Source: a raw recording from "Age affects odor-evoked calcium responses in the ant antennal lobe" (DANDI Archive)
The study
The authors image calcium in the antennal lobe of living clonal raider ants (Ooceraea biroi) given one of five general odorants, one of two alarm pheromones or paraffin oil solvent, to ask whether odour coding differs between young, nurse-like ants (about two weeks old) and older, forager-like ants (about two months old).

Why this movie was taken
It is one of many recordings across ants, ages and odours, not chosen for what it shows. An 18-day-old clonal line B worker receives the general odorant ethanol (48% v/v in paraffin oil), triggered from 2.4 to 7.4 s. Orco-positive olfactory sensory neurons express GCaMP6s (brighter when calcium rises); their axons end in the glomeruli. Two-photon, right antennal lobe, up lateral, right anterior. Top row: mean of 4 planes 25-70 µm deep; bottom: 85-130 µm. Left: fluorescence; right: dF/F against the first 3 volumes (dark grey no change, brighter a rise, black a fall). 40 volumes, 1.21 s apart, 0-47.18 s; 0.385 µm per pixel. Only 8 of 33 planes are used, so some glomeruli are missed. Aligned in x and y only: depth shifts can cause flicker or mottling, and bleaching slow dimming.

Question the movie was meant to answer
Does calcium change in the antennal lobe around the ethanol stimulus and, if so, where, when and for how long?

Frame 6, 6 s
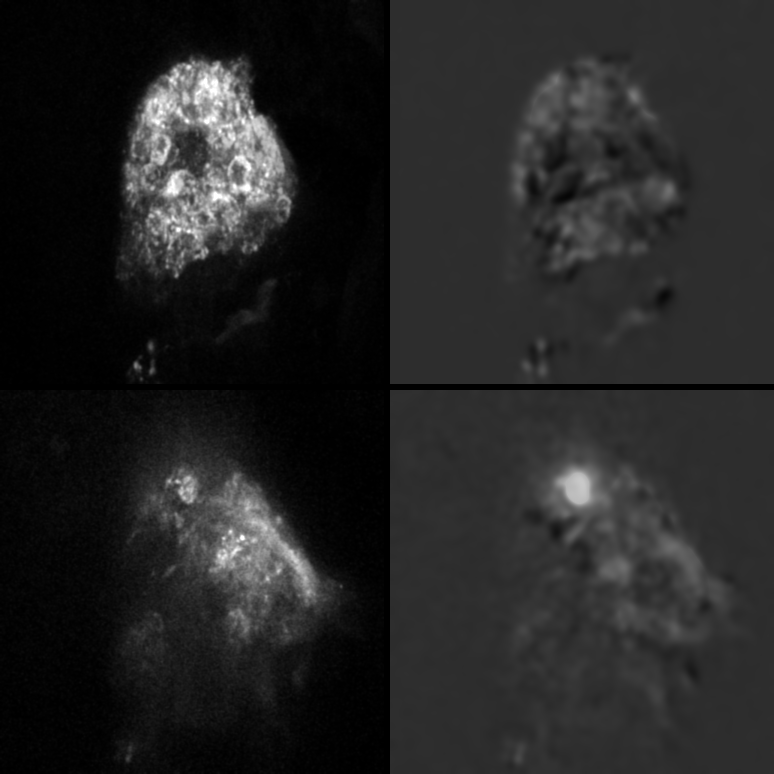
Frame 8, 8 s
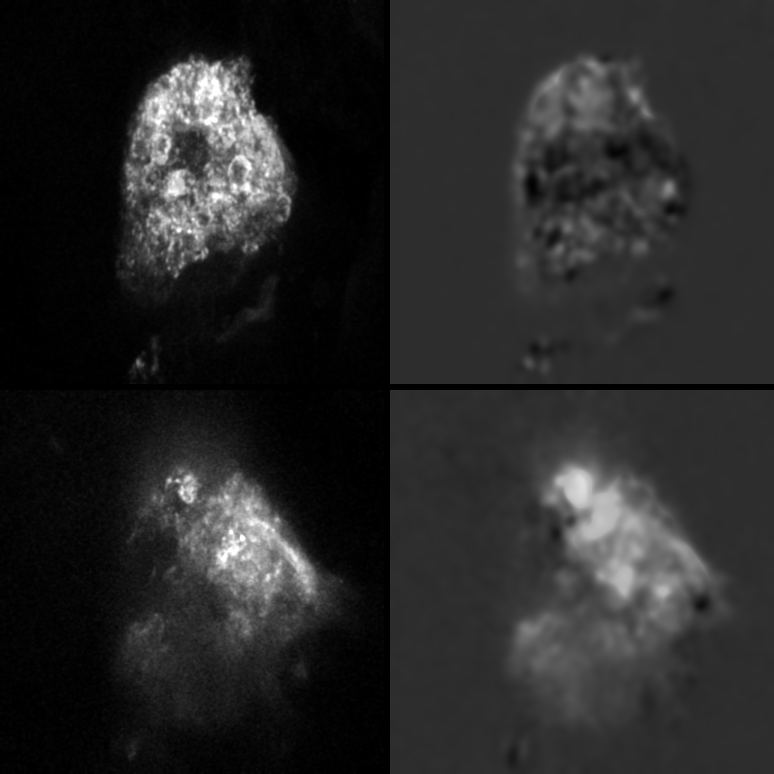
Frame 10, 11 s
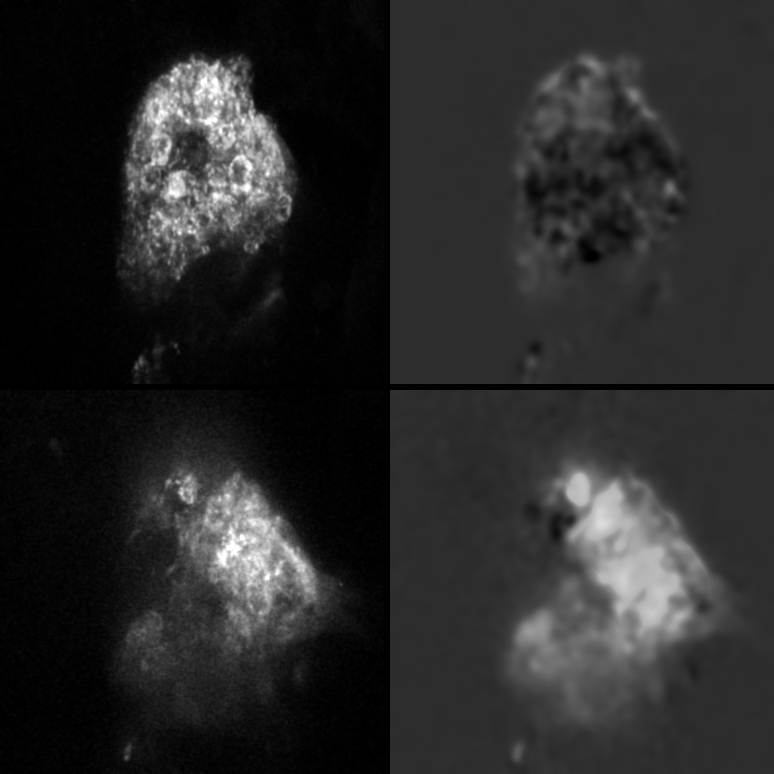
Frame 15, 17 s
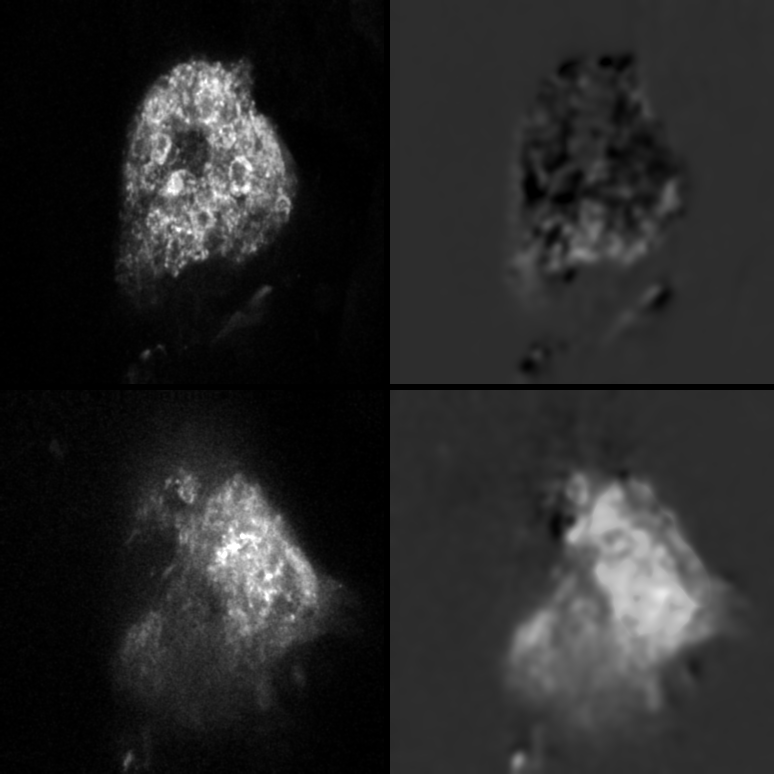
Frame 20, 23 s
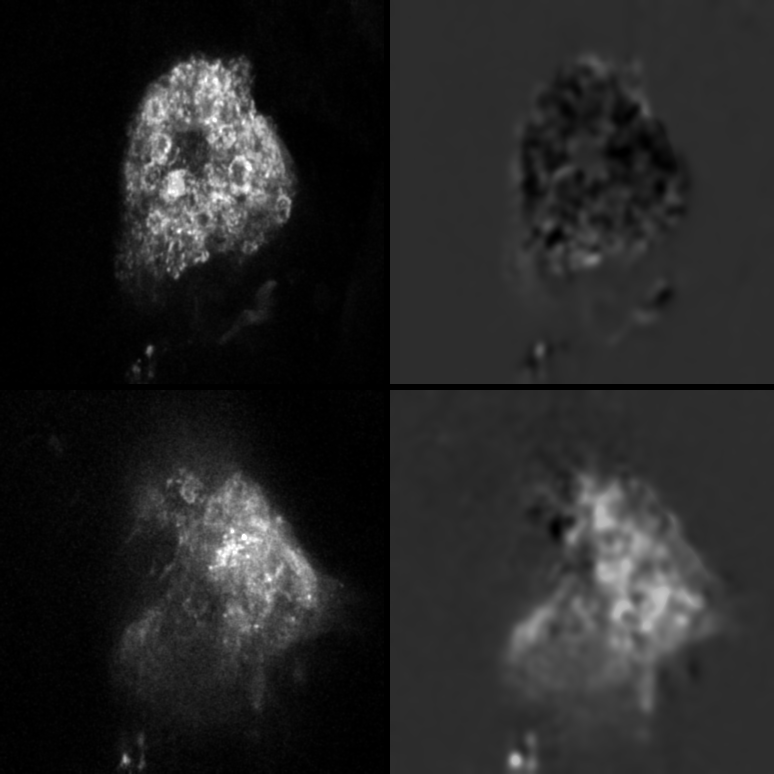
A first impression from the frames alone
The ethanol response has a focal early phase and a broad late phase that peaks after the trigger ends. Seen: one deep site jumps at 4.8 s and peaks at 8.5 s. The neighbouring and central terminals stay weak until about 6 s, surge between 6 and 8.5 s around the end of the trigger (7.4 s), peak at about 12 s and decay over about 20 s. Established: GCaMP6s and residual odour lengthen decays, but a shared indicator and stimulus do not easily give peaks 3-4 s apart. Inference: the late phase may reflect less sensitive receptors, an offset response, or modulation of sensory terminals by local circuits. A code that changes from one glomerulus to many during a single pulse would carry timing as well as identity.

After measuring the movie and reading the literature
One early glomerulus, then a late broad response
In one young ant, ethanol first lit up a single spot in the brain's smell centre and, about three seconds later, much of the deeper part, in both ethanol trials we could open from that ant but in neither of two other ants, whose imaged depths may not match.

What would settle the cause could not be run: there is no vapour measurement, no pulse-length series and no solvent movie. The claim is therefore about timing in one ant.

Ethanol drives this young ant's antennal lobe in two steps, in 2 of 2 ethanol trials opened. In the deep planes of the main movie one lateral glomerulus rises first, at half its peak by 4.7 s and maximal at 8.5 s. Most of the deep lobe is nearly flat at 4.8 s, reaches half-peak around 8 s, peaks at about 12 s and takes until 21-25 s to fall by half. Few pixels fall between: 8% rise before 5.5 s, 2% at 5.5-6.5 s, 71% at 6.5-10 s. The anterior edge is an exception with intermediate timing.

In the second trial the early site reaches half-peak at 4.4 s and the others at 7.4-8.3 s, with smaller amplitude. Latency maps correlate between trials in blocks (rho 0.87), also within the late group alone (0.77). Propionic acid in the same ant gives no late wave, though that trial has strong motion. Two other young ants given ethanol show no clear deep response, but their deep panels show different anatomy, so this may be sampling. Averaging and haze leave the number of late glomeruli unknown.

The first reader argued that one stimulus and one indicator do not easily give peaks 3-4 s apart. That is too strong. The late trace is well described by the early trace above a threshold followed by a slow filter (R2 0.99 and 0.97), and nearly as well by a slow filter, with or without delay (0.92-0.96). Threshold alone fits badly, and late regions outlast the early one clearly in the main trial, only modestly in the second. So late recruitment with slow kinetics is the simplest reading, but a delayed motif is not excluded. A pure offset response is disfavoured in the main movie, since the rise is visible at 6.0-7.3 s, less so in the second trial. Slow release of odour and coupling between neurons remain open.

The source paper, as far as readable, does not analyse this; its peak maps average frames 9-14. The kind is known: fly receptor axons show on, off and prolonged responses, locust receptor neurons delayed and offset motifs, and some ant projection neurons peak after the odour. What is left as new is the order, one glomerulus then a broad region, in the sensory axons of one ant. A pulse-length series with an odour detector at the antenna would decide.

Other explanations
1) Delayed or offset firing motif of the sensory neurons. For: known in locust receptor neurons and fly receptor axons; a delay fits nearly as well. Against pure offset: the rise begins at 6.0-7.3 s in the main movie; but Methods (3 s delay, 5 s pulse) put the end near 8 s and arrival was not measured. In the second trial the late onset is 7.3-8.5 s, so offset is less well excluded there. About 20%. 2) Local circuit modulation or spread between coupled sensory neurons. No direct test; the nerve-entry signal is too noisy to decide. About 10%. 3) Stimulus artefact: slow build-up or release from tubing, or traces of a broadly active alcohol in the shared manifold. For: one ant only, odour not measured, long decay. Against: the early site declines while the late sites rise. About 15% as sole cause. 4) Depth motion, projection or scatter: below 5% for the two phases themselves; see tried_and_rejected. But haze means the number of late glomeruli is unknown: the late rise in each region is close to that of its surround (for example second focus 463 against 439 units). 5) Solvent or airflow: unlikely, since propionic acid in the same vehicle gave no late wave and Methods say each ant was first checked with paraffin oil; no solvent movie tested.

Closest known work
Nearest: PMC5960692 (opened, passages): fly receptor-axon calcium in glomeruli; on, off and prolonged responses are all common (medians 25, 44, 27%) and the post-odour pattern differs from the odour pattern. Same: sensory axon calcium, pattern changes around odour end. Differs: fly, pulses measured as near-rectangular, post-odour receptor patterns not reproducible between trials, whereas the latency map here repeats. Left as new: the one-glomerulus-then-broad order in ant sensory axons, in one ant. PMC9925048 (opened, passages): locust receptor neurons have excitatory, delayed, offset and inhibitory motifs; spikes, no glomerular map. PMC2841603 (opened, passages): ant Camponotus fellah projection neurons; some glomeruli peak after stimulus end; output neurons, hundreds of ms. PMC3474990 (opened, passages): honeybee, more glomeruli recruited at higher concentration with slower decay; between concentrations, not within one pulse. PMC11449909 (opened, passages): slow odour-device dynamics as a cause of slow offset. PMC11265976 (opened): source paper, no timing analysis of ethanol found.

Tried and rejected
Could processing make it? Averaging four planes mixes glomeruli and hides their number, but cannot make two regions of the same panel differ by 3.5 s; one volume takes 1.21 s, so plane timing adds less than that. dF/F on three baseline volumes cannot either: absolute rises show the same order. Depth drift is real, but the order repeats and the fine structure of the late rise is stable between frames 9 and 12 (r 0.78 and 0.74). In the main movie part of that structure follows baseline brightness (r 0.42; 0.11 in the second trial). Also rejected or inconclusive: saturation and duplicated frames; pure threshold; nerve-entry signal; the same response in other ants. Only one positive control in another ant: deep foci with 4-methyl-3-heptanol. Searches for the related 2023 ant paper did not return it.

